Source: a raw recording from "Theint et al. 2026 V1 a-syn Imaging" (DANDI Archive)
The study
Lewy body dementias involve alpha-synuclein aggregates in cortical neurons and impaired visual perception. Thy1-jRGECO1a mice were injected in primary visual cortex (V1) with alpha-synuclein pre-formed fibrils, which seed aggregates, or a control solution, then imaged awake through a cranial window over the following months, to ask how the pathology affects spontaneous and visually evoked neuronal activity.

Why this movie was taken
It is one of many recordings, not chosen for its content, and may be uneventful. The mouse, awake and head-fixed, faces a black screen 2 months after injection; which injection it received is not stated. Two-photon imaging, upper layers of V1. Left: jRGECO1a fluorescence, brighter when neurons and their processes fire; it does not report aggregates. Right: same field, rise above each pixel's 30th percentile in this clip (dF/F, black 0% to white +63%); faint flickering grain is photon noise. The clip is 59.6 s of a longer recording: 150 frames, 0.4 s apart, each averaging 4 raw frames (10 Hz), so fast events are blurred. Frames were rigidly aligned (largest shift 10 raw px); motion in depth remains and bleaching is uncorrected. Pixels are 1.1 µm, each panel about 410 µm wide.

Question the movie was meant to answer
What spontaneous activity, if any, occurs in this field, where and when, and how can it be told from motion and noise?

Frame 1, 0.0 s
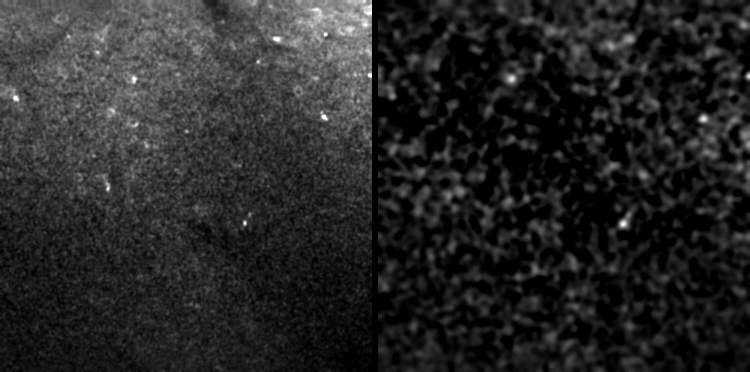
The field holds the upper layers of V1, where pyramidal cell bodies sit among a dense neuropil of dendrites and axons. In Thy1-jRGECO1a mice, the sensor is carried mainly by excitatory neurons. Spikes open voltage-gated calcium channels, calcium binds jRGECO1a, and fluorescence jumps within tens of milliseconds; in these mice it then halves in only about 110-180 ms (PMC6181368), so a short burst can be gone by the next 0.4 s frame. Even facing a black screen, awake V1 normally fires, driven by recurrent input and by arousal and locomotion. The recording asks whether that spontaneous activity is altered after injection; neither the treatment nor any aggregates can be read from this image.

At this moment the tissue shows no convincing firing. Resting fluorescence is diffuse, stronger toward one edge, with a shadow there probably cast by a surface vessel. Few somata stand out; one faint ring about 10 µm across fits a neuron with sensor in its cytoplasm and little in its nucleus. The brightest objects are compact puncta, possibly sensor accumulated in lysosomes (known in these mice, PMC6181368) or lipofuscin. The strongest dF/F spots, including the one with a short tail, lie on these puncta, so a slight depth shift or early bleaching could explain them. A calcium transient should rise and decay within a soma, process or neuropil patch while neighbouring puncta stay steady.

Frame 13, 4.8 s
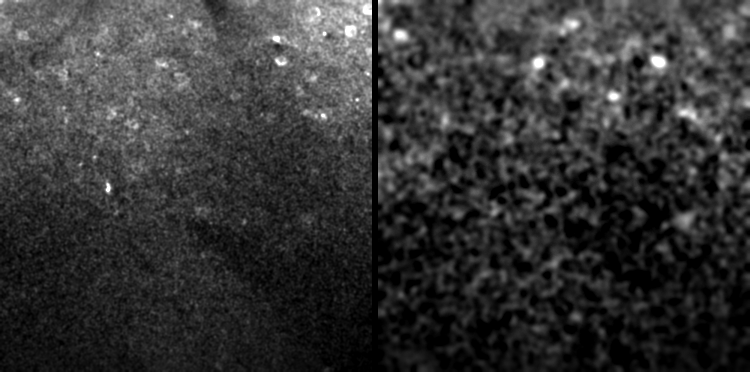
Individual V1 neurons now appear to fire, first sparsely, then several together. From 1.6 s, soma-sized spots brighten one or two at a time at different places, most of them gone by the next view 0.8 s later. This fits brief bursts of spikes in separate pyramidal cells. By 4.8 s at least four somata light up together, the clearest a ring about 13 µm across, with calcium signal in the cytoplasm around a dark nucleus. The surrounding neuropil rises with them, by about 11% after a smaller step at 4.4 s and mostly in the better-labelled half, probably from shared recurrent input or an arousal change, though whether the mouse moved is unknown.

The opening second shows what a focal shift looks like here: until 0.8 s the resting puncta stand out about 30% less than later, one fades and others come up, supporting the suspicion that the first dF/F spots were focal. From about 2 s the puncta hold, and at 4.8 s their contrast is unchanged while somata and neuropil brighten. Firing therefore explains the isolated flashes and the group rise better than tissue motion does.

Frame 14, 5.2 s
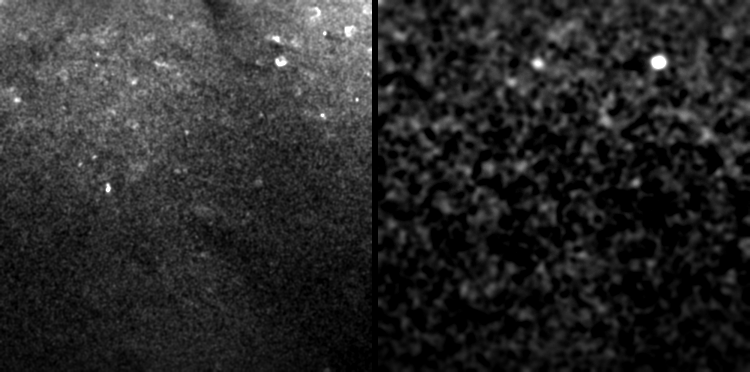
The brief shared activity breaks up within 0.4 s, leaving mainly one neuron with high calcium. The ring-shaped cell that was clearest at 4.8 s brightens further and over a larger area, so it probably kept spiking while its neighbours stopped. A second soma remains elevated but is slightly dimmer, so it too probably fired again or stopped only moments ago. At least two other somata drop nearly to the noise level, and most of the neuropil rise around them subsides, consistent with a short surge of common input ending.

Those drops need no help from motion: jRGECO1a halves in under 0.2 s in these mice (PMC6181368), so a cell that stops firing loses most of its signal before the next view. Resting puncta also keep their contrast across the change. By the same reasoning a signal that lasts from one view to the next, as in the ring cell, means continued spiking rather than a slow tail. Its growing signal against a falling background is the best evidence for firing so far.

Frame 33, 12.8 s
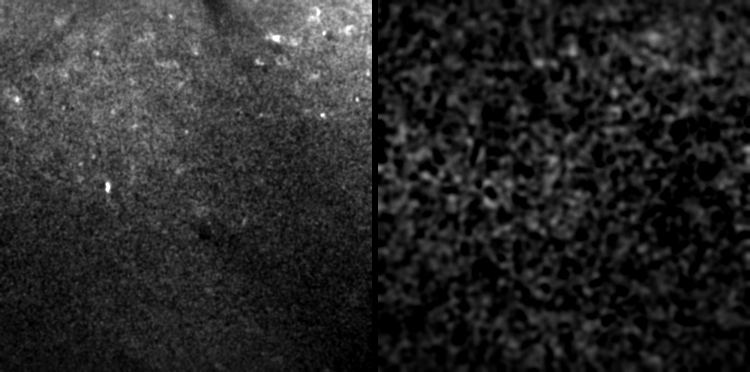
The ring cell stays bright at 5.6 s and has stopped firing by 6.0 s, so it spiked for about a second. V1 then returns to sparse, staggered activity in other neurons. At 6.8 s a soma lights up together with a thin straight process about 25 µm long, as expected when a burst also loads a pyramidal cell's proximal dendrite with calcium. A cell near the far edge of the better-labelled tissue fires at 5.6-6.0 s and again at 8.4-8.8 s, and a few separated somata brighten at 7.6 s. The ring cell fires again, at about half its earlier strength, at 10.8-11.2 s. Each burst lasts one or two views, which fits brief, uncoordinated spiking. By 12.8 s almost nothing stands out above photon noise.

The neuropil brightens over a broad patch at 6.4 s, resembling shared synaptic input, but resting puncta lose contrast at that moment and recover by 6.8 s, so a small depth shift contributes. Beside the ring cell, a crescent-shaped cell swells at 7.6 and 11.6 s, which could be repeated firing or refocusing. Puncta are sharp at 12.8 s, so that quiet is probably real among the cells in focus.

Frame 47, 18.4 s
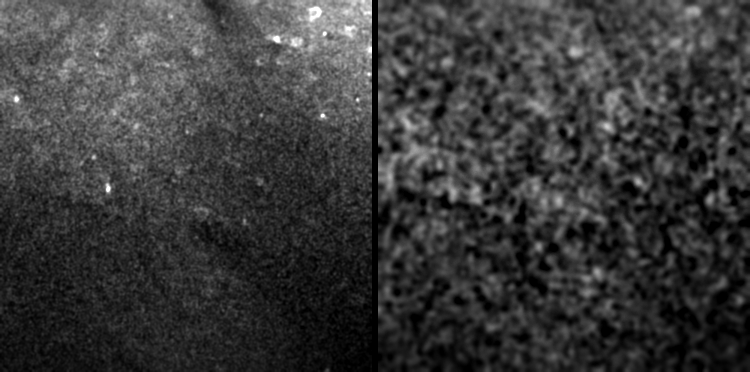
V1 fires in scattered neurons, then several cells burst just before a broad rise across the neuropil at 18.4 s. At 13.2 s the ring cell fires strongly again and fades over the next views, and a crescent-shaped soma with a short tail, nearly 300 µm away and already active at 7.6-8.0 s, brightens with it. That soma stays raised to 14.4 s and returns weakly at 16.0 and 17.2 s. A third soma brightens at 13.6 and 17.6 s. Such repeats at fixed places, while puncta hold their contrast, suit neurons that fire again and again.

At 18.0 s at least four somata flare together as the neuropil lifts by about 7%, and by 18.4 s they are dark while signal has doubled to about 14% across the whole field. Somatic spiking leading a neuropil rise would fit a brief surge of shared drive to many dendrites and axons, perhaps with an arousal change, which this recording does not show. Puncta keep their contrast and the fine structure of the tissue is unchanged at the peak, so displacement is a weaker explanation here than at 6.4 s.

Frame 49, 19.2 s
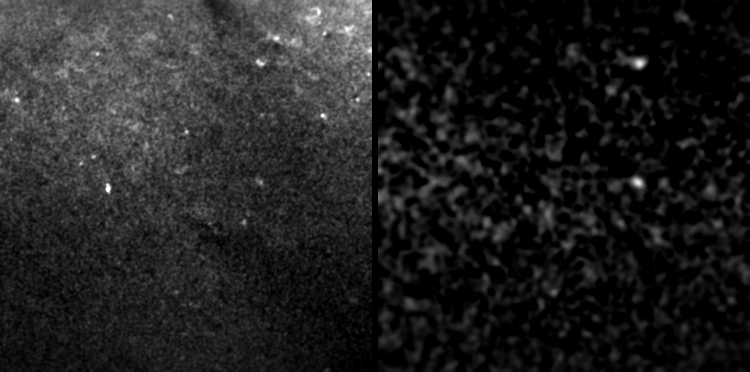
The broad rise ends within 0.8 s, and a few V1 neurons fire as it subsides. The best candidate is the soma that showed its dendrite at 6.8 s: it is barely above background at 18.4 s, peaks at 18.8 s and is dimmer but still clear at 19.2 s. Because jRGECO1a halves in under 0.2 s in these mice, that fade probably reflects spiking that thins out rather than a slow tail. Two somata about 40 µm apart flash together at 18.8 s and are gone 0.4 s later, as short bursts would be; both flashed earlier, one at 3.2-3.6 s and the other at 4.8-5.2 s, so they are probably neurons. At 19.2 s the crescent beside the ring cell brightens, possibly another cell and its proximal process.

The neuropil signal falls from about 14% to 9% and then to baseline in two steps, a pace that clearing calcium can easily follow. Resting puncta, taken together, keep their contrast throughout, so fading synaptic drive explains most of the fall, although single rings still change outline. The largest punctum is saturated and so is a poor gauge of small depth shifts.

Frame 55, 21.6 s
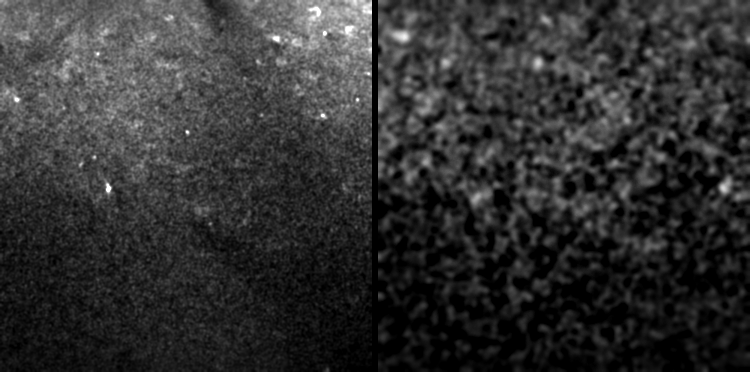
The neurons that closed the last surge fall quiet, other single cells fire in turn, and the neuropil then rises broadly again. The soma that peaked at 18.8 s fades through 19.6 s and is nearly lost by 20.0 s, longer than calcium clearance and sensor unbinding alone would take after a single burst, so it probably kept firing at a falling rate. The crescent-shaped cell stays bright to 20.4 s, which suits sustained firing. A different soma flashes at 20.0 s, leaving only a faint ring 0.4 s later, and other somata brighten at 20.8 and 21.2 s, so this firing looks staggered rather than synchronous.

By 21.6 s the neuropil brightens by about 12%, over the better-labelled half of the field, building from a weaker rise at 21.2 s, with a few soma-sized spots within it. Shared synaptic drive would do this. The large ring and the puncta hold their contrast, favouring calcium; the crescent cell's loss of signal is an ordinary end to its firing rather than evidence of a depth shift.

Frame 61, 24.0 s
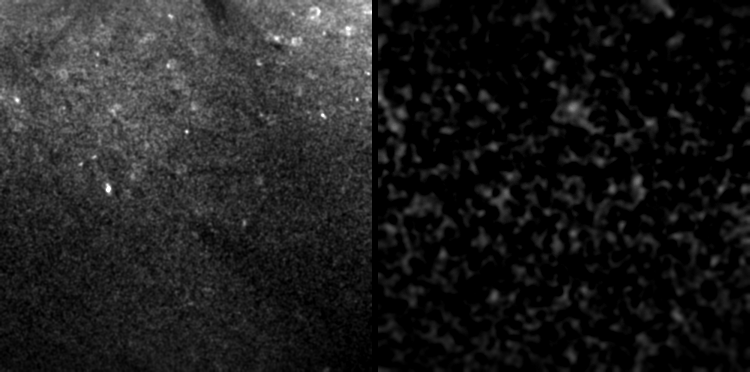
Single V1 neurons keep firing in turn while a broad neuropil signal falls, rises again and collapses around them. The crescent-shaped soma that fired at 13.2 s is faint at 22.0 s, peaks at 22.4 s as most of the neuropil falls, and is nearly lost by 22.8 s. Its rise against a falling background favours a short burst of spikes, and its quick fall is what jRGECO1a should show in these mice. At 23.6 s a ring-shaped soma and a neighbouring cell also brighten modestly, and both are back near background by 24.0 s.

The neuropil rise at 22.8 s, again about 12%, spans nearly the whole field, including the poorly labelled half, unlike the one at 21.6 s. Resting puncta keep their contrast at that moment, so widespread synaptic drive is the better explanation. By 23.6-24.0 s individual puncta do change, some fading and others sharpening, as the signal drops almost everywhere, so refocusing may contribute to the fall and this is not proof of silence. A soft patch over one soma is the only candidate left. The very bright flash at the field's edge at 23.2 s lasts one view and may be tissue shifting in.

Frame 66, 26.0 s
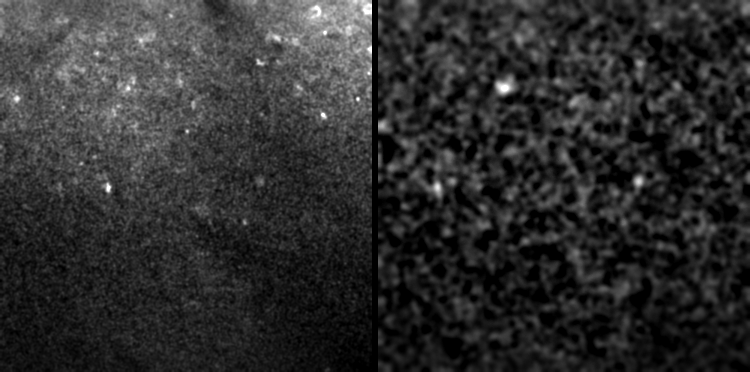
V1 passes through a lull and then several neurons begin to fire as a broad signal returns. The compact body seen at 24.8-25.2 s while the nearby neuropil is dark is a doubtful neuron: the same crescent was already bright in the opening second, when the focal plane was offset, so refocusing explains it at least as well as a burst. The brighter spot at 26.0 s lies about 10 µm away and is a better candidate, because it also flashed at 9.2 s, well apart from any change at the crescent. A soma also brightens at 26.0 s that fired at 6.8 and 18.8 s.

The broad signal is absent at 24.4 s, appears first in the poorly labelled half, about 4% by 25.2 s, then covers the field by 26.0 s, strongest in the better-labelled half. In other work, cortical waves cross this distance in well under a second. The early rise coincides with a slight loss of fine structure at 25.2 s, so tissue tilt may explain the slow spread; the jump at 26.0 s comes with puncta at their usual contrast and is more likely shared synaptic drive.

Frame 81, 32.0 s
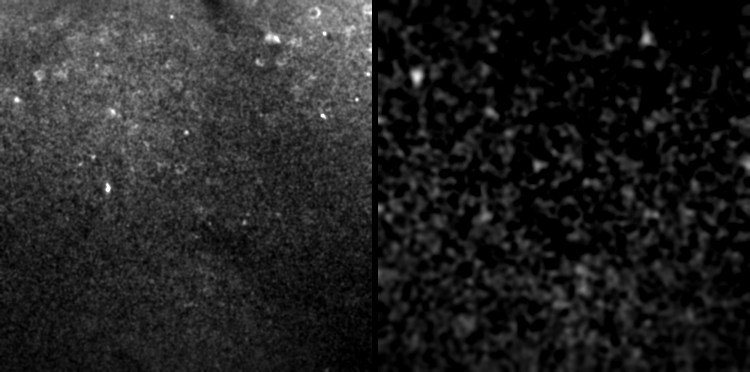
One V1 neuron fires for about five seconds, the longest activity so far. Its soma, about 12 µm across, is raised at 26.0 s, bright from 26.4 to 28.4 s, dim at 28.8-29.2 s, and bright again from 29.6 to 30.8 s before fading by 32.0 s. Since jRGECO1a halves in under 0.2 s in these mice, only renewed spiking can hold calcium up this long. This is the cell that showed a dendrite at 6.8 s. Other neurons join briefly: the spot that lit at 26.0 s opens into a clear ring with a dark nucleus at 26.4 s and fades over the next view, a second soma about 30 µm from it is bright at 27.2 s and largely gone by 27.6 s, and several scattered sites light at 28.8 s.

At 30.0 s the tissue has clearly moved: even the largest punctum smears, puncta lose about half their contrast, and dF/F splits into bright and dark crescents, so the neuropil rise then is suspect. The first cell is bright before and after that jolt, so its return does not depend on it.

Puncta are sharp again by 32.0 s, when the better-labelled half is almost dark. One ring-shaped soma stands out there, probably firing.

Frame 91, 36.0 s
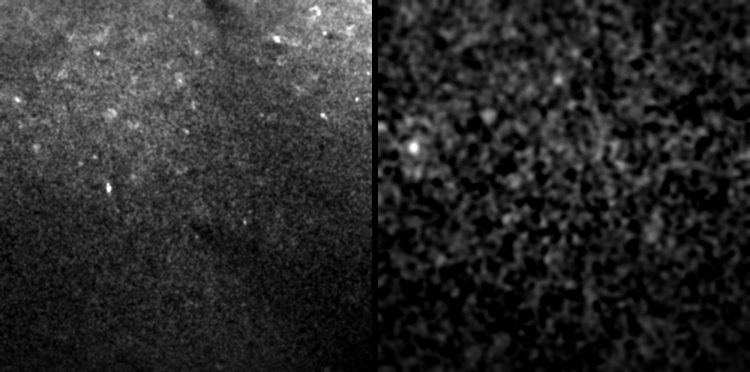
V1 ends one cell's burst, passes through roughly two quiet seconds, then a neuron fires convincingly. The soma that stood out at 32.0 s brightens further at 32.4 s and falls to a trace by 32.8 s while puncta hold, which suits a burst of under a second. From 33.2 to 34.8 s almost no soma rises clearly above photon noise; the one spot, at 33.6 s, is the compact body whose earlier flashes could have been refocusing. The large resting ring and main puncta persist, so this is probably a real lull among cells in focus.

At 35.2 s the ring cell that fired at 4.8-5.6 s and 13.2 s fires again, and it is still bright at 35.6 s. Its outline is the same as before and nearby puncta hold, as expected if spikes load its cytoplasm with calcium. By 36.0 s its dF/F is gone, the quick fall expected of jRGECO1a in these mice once spiking stops.

A different, compact spot flares at 35.6 s and strengthens at 36.0 s, two others rise weakly, and the neuropil brightens by about 6%, mainly across the better-labelled half. Puncta keep their contrast, so shared synaptic drive explains this better than displacement.

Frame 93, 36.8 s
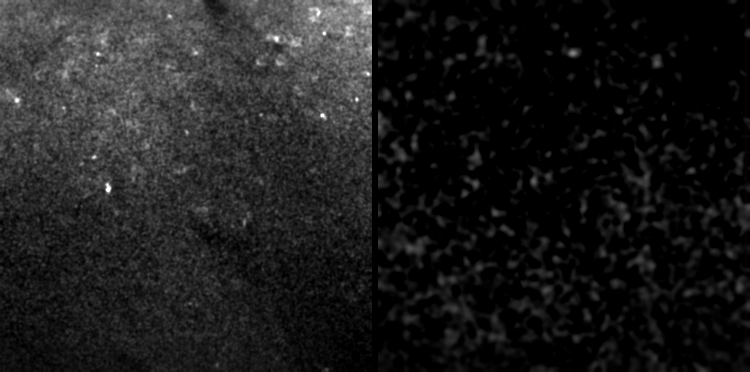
Neuronal firing passes from one V1 site to another as the broad signal collapses. The compact spot that flared at 35.6-36.0 s leaves only a weak trace at 36.4 s and is lost by 36.8 s, the pace expected when spiking stops and jRGECO1a clears within a few hundred milliseconds. At 36.4 s a different soma-sized spot brightens strongly while the neuropil is falling, then keeps a small residue at 36.8 s. It flashed in the same way at 3.2-3.6 and 18.8 s, so a neuron that fires occasionally is likely; a small punctum sits there at rest, which leaves a brief focal shift as an alternative.

By 36.8 s the better-labelled half is nearly dark in dF/F, about 6% below its level two views earlier at rest, while faint signal remains in the poorly labelled half. Resting puncta are as sharp as before, so a pause in ongoing synaptic drive explains the drop better than displacement, though a slow change in the light reaching the tissue cannot be ruled out.

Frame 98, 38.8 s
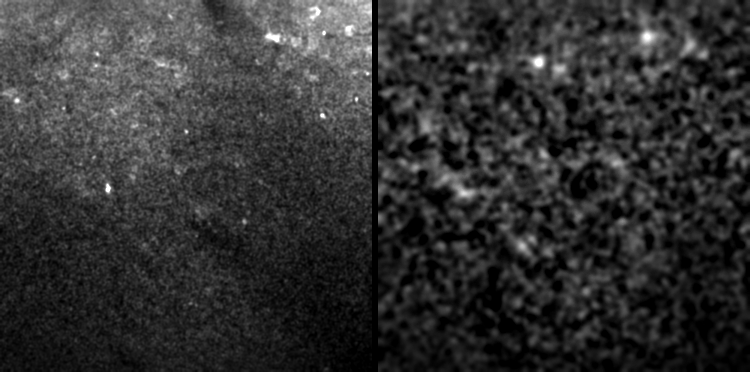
V1 shows two broad rises in quick succession, the second with several somata firing inside it. The field stays nearly silent at 37.2 s. At 37.6 s the neuropil lifts slightly and several scattered soma-sized spots brighten. Nearly all of this is gone by 38.0 s, which short bursts would allow, since jRGECO1a halves in under 0.2 s in these mice.

A second rise appears at 38.4 s and reaches about 10% over most of the field by 38.8 s. Two sites stand out at that moment: a soma in the better-labelled neuropil, which also fired at 4.8-5.2 and 18.8 s and flashed at 37.6 s, and the pale cell beside the vessel shadow, which makes its neighbouring punctum look like one elongated body. They are probably bursting together under common input. Resting puncta keep their contrast across both rises, so a shift of the whole tissue is unlikely, although a local one at the vessel edge remains possible. Persistence of either site into the next view would point to continued spiking.

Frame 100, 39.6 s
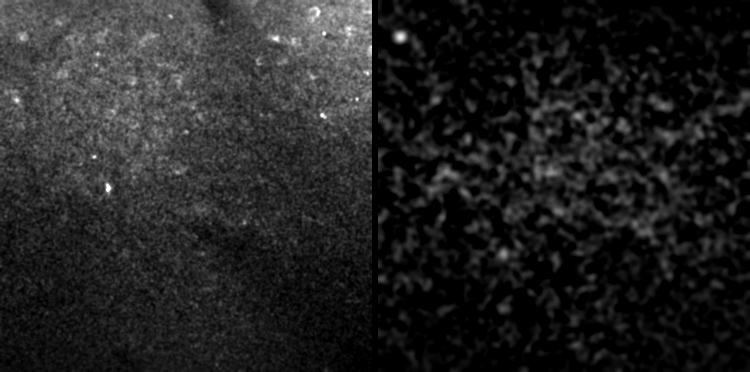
As the second broad rise subsides, its active V1 neurons fall quiet at different rates. The soma in the better-labelled neuropil, brightest at 38.8 s, is dimmer but still distinct at 39.2 s and nearly lost by 39.6 s. That is slower than jRGECO1a clears, so it probably fired on for a fraction of a second. The pale cell beside the vessel shadow drops most of its signal within 0.4 s, as a single short burst would. A third small site, near the largest punctum, is raised at 38.8 s, strengthens at 39.2 s as the background falls, and is largely gone 0.4 s later.

By 39.6 s the neuropil signal has left the better-labelled edge and survives weakly across the middle of the field. Puncta hold their contrast, so fading synaptic drive is the simplest account of the drop. One soma far from the vessel shadow flares strongly against this low background, as it did at 4.8 and 21.6 s. That favours firing, though whether the signal outlasts this view is not yet shown.

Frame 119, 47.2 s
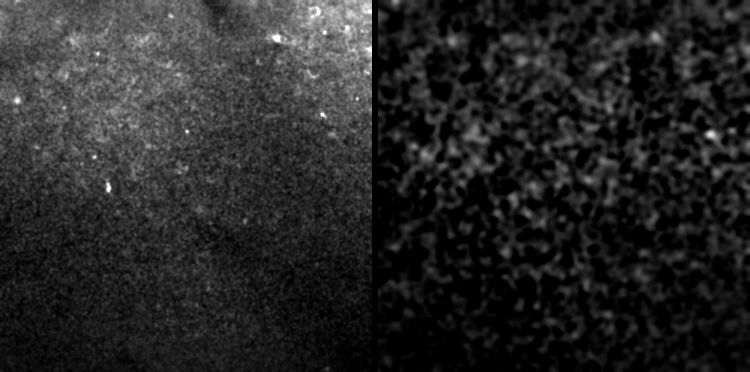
V1 continues to fire sparsely, mostly one neuron at a time, with a few coincidences. The cell that flared at 39.6 s keeps about half its signal at 40.0 s and is dark by 40.4 s, so it spiked across more than one view. At 41.6 s four somata brighten together as a modest neuropil rise ends. The strongest, in the poorly labelled half, stays at its peak to 42.0 s, fades at 42.4 s and is lost by 43.2 s: about a second of firing. At 44.0-44.8 s other cells flash in turn, including one that also fired at 36.0 s. The large ring beside the vessel shadow fills in at about 43 s and recovers its dark centre by 44.8 s; spikes should load mainly the cytoplasm, so a local focal shift may contribute.

The best case of sustained firing late in this interval is a soma far across the better-labelled tissue, raised from 46.4 to 47.2 s; it fired at 5.6 and 8.4-8.8 s too. The weak rise beside the vessel shadow at 46.0 s lies on the punctum rather than on its pale neighbour, so it is poor evidence of spiking. Neuropil rises of about 6% at 46.0-46.4 s and 47.2 s come with sharp puncta and probably reflect shared synaptic drive.

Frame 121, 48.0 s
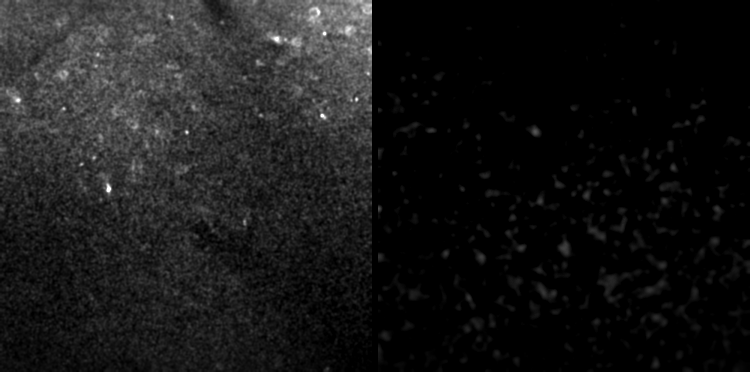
The broad V1 signal collapses within 0.8 s, to about 10% below the field's usual level, so ongoing neuropil activity has probably paused along with the last surge. By 48.0 s the better-labelled half is almost black in dF/F, and the poorly labelled half has fallen too, though a little less. Resting puncta are as sharp as before and the fine structure of the tissue is unchanged, which argues against displacement. A fall in excitation light would dim the puncta as well, and they do not dim, so fading synaptic drive is the likeliest cause, though not a proven one.

The soma across the better-labelled tissue that had been firing since 46.4 s is still raised at 47.6 s and lost by 48.0 s, as expected when its spikes stop and calcium clears. Another soma-sized spot near the largest punctum flashes at 47.6 s and leaves no tail, which a brief burst allows.

The pale cell beside the vessel shadow shows no dF/F of its own here; it is simply easier to tell from its bright punctum as the background darkens.

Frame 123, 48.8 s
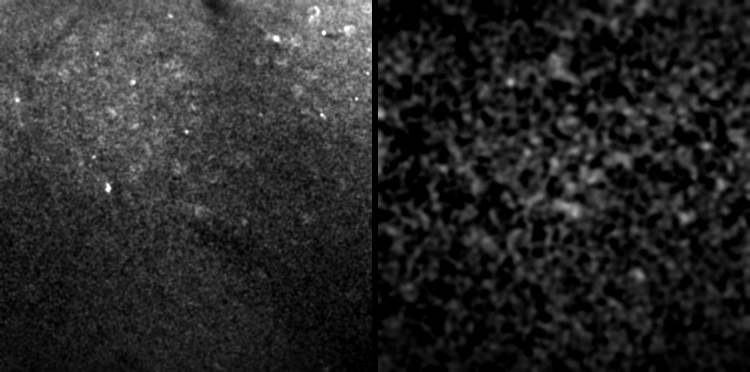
V1's broad signal returns within 0.8 s of collapsing, most simply because shared drive to its dendrites and axons resumes. At 48.4 s the field is still mostly dark, with small patches of raised dF/F in the mid-field neuropil. By 48.8 s weak signal, about 6% above the usual level, covers nearly the whole field, strongest across that middle zone. Resting puncta keep their contrast through the drop and the return, so the tissue as a whole has not visibly changed depth.

One exception is local: a sharp compact body appears in the better-labelled tissue and gives its own dF/F spot. It is the same body that showed in the opening second and at 24.8-25.2 s, so it may be a small cell that fires or a structure that drifts in and out of focus.

A second candidate is an elongated body beside the second dark band, perhaps a soma with a proximal process. It is faintly visible at rest and brightens only slightly at 48.8 s, little more than the surrounding neuropil, so it is weak evidence of firing.

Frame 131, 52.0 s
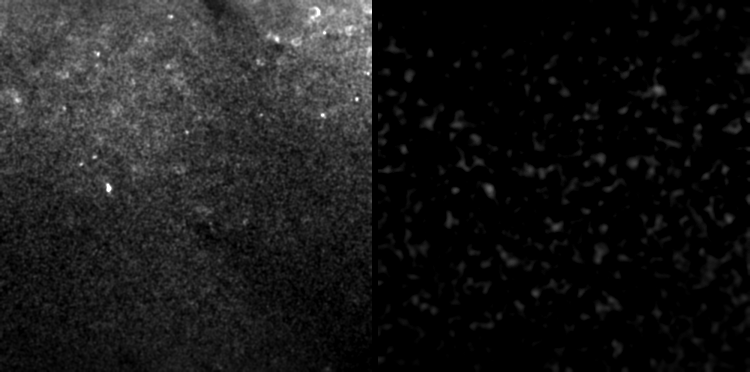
V1's broad signal peaks again and then drains away, with one small rebound, ending in near silence among the cells in focus. It is about 10% up at 50.0 s, half that at 50.4 s and patchy by 50.8 s; it lifts briefly at 51.2 s, when a soma far across the better-labelled tissue flashes, and is almost absent by 52.0 s. Fading synaptic drive would produce this. At the 50.0 s peak, however, puncta lose about a tenth of their contrast and the fine structure softens slightly, so tissue displacement contributes more here than in most of the other rises.

At 50.0 s several soma-sized sites brighten together, as shared input could cause, and most vanish within 0.4 s, as brief bursts of jRGECO1a signal do. One is the pale cell beside the vessel shadow, bright as at 38.8 s and still partly raised at 50.4 s, which favours firing.

The body beside the second dark band is near rest at 49.2 s, raised at 50.0 s, weaker at 50.4 s and back to rest by 50.8 s. That supports a short burst, but its resting outline changes from view to view and the focus is imperfect at the peak, so motion is not excluded.

